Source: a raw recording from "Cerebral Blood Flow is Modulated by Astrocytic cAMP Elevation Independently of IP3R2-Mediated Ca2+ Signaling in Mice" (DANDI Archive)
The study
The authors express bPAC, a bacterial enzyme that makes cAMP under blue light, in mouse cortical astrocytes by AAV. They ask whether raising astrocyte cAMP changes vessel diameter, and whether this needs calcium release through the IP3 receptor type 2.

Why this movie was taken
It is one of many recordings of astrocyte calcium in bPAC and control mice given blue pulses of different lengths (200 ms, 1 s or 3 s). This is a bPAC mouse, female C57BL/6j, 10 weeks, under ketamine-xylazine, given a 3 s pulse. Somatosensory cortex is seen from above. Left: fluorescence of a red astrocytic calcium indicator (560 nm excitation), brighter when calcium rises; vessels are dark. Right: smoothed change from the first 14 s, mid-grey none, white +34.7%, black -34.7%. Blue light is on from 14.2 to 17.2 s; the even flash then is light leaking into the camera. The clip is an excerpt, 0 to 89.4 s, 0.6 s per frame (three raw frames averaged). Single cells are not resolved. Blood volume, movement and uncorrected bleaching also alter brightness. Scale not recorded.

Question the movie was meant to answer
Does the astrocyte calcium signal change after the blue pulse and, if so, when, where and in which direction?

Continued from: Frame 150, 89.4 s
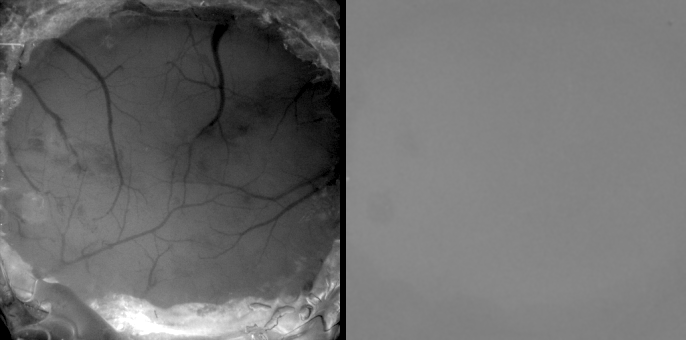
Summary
Astrocytes tile the cortex and contact vessels with endfeet. bPAC lets blue light make cAMP inside them, which may promote calcium release through IP3 receptor type 2. Before the pulse (0-13.8 s) the population was steady, with no wave or hotspot. At 14.4 s only camera leak appeared, but by 15.0 s the exposed cortex was brightening well beyond the steady leak. With leak removed, the signal peaked near 16.2 s at about +52% on the side with brighter resting fluorescence, +41% at mid-cortex and +28% opposite, and began to ease while the light was still on. After light-off at 17.2 s it fell everywhere together, to about +12-21% at 20.4 s and +6-13% at 24.0 s. A slower, fluctuating component followed: about +9% on the brighter side at 40.2 s and +3% at 89.4 s. Pial vessels stayed within about 5% of their starting width. This course fits a cAMP-driven calcium rise followed by clearance.

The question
Yes, the astrocyte signal changes, and it increases. The rise starts between 14.4 and 15.0 s, within about 0.8 s of light-on, and reaches half its peak near 15.1-15.2 s across the cortex, without a front. It is larger on the side with brighter resting fluorescence, though constant background may exaggerate that gradient. It falls quickly by 24.0 s, then slowly until 89.4 s, with no undershoot or separate delayed rise. Indicator photoactivation is an unlikely cause. Two control mice (0.2 and 1 s pulses) showed only leak and bleaching, and a 0.2 s pulse in this same mouse gave a rise that kept growing for about 2 s in the dark. Two other bPAC mice given 3 s responded similarly. No control at 3 s was examined, so a dose-dependent artefact is not fully excluded, and only knockouts can test the receptor.

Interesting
1. The decline has a fast phase (time constant about 2 s onto a raised plateau) and a slow one lasting about a minute (18.0-89.4 s). Calcium falls faster than bPAC's cAMP probably does, since a bPAC-driven cAMP signal in neurons took about 10 s to halve (PMC8522238). Store depletion or receptor inactivation may end the first phase, and lingering cAMP sustain the second. I am confident of two phases, not of the cause. A cAMP sensor imaged alongside calcium, and a second pulse during the slow phase, would test this.

2. A round patch, slightly bright at rest, gained less (20.4, 40.2 s), in absolute as well as fractional terms. Extra calcium-insensitive fluorescence alone would not lower the absolute gain, so its astrocytes may be altered or fewer. The reduced rise is clear, its cause is not. Two-photon imaging and histology for GFAP, indicator and bPAC would distinguish these.

3. In the slow phase the tissue swung by one to four percentage points every several seconds, more than before the pulse, and the long lower vessel paled as tissue brightened (39-40, 52, about 62 s). Vasomotion is a likely contributor, but the swings were largest where the response was largest, so calcium may fluctuate too; confidence is low. Simultaneous reflectance imaging of haemoglobin and vessel diameter, with a calcium-insensitive indicator, would test this.

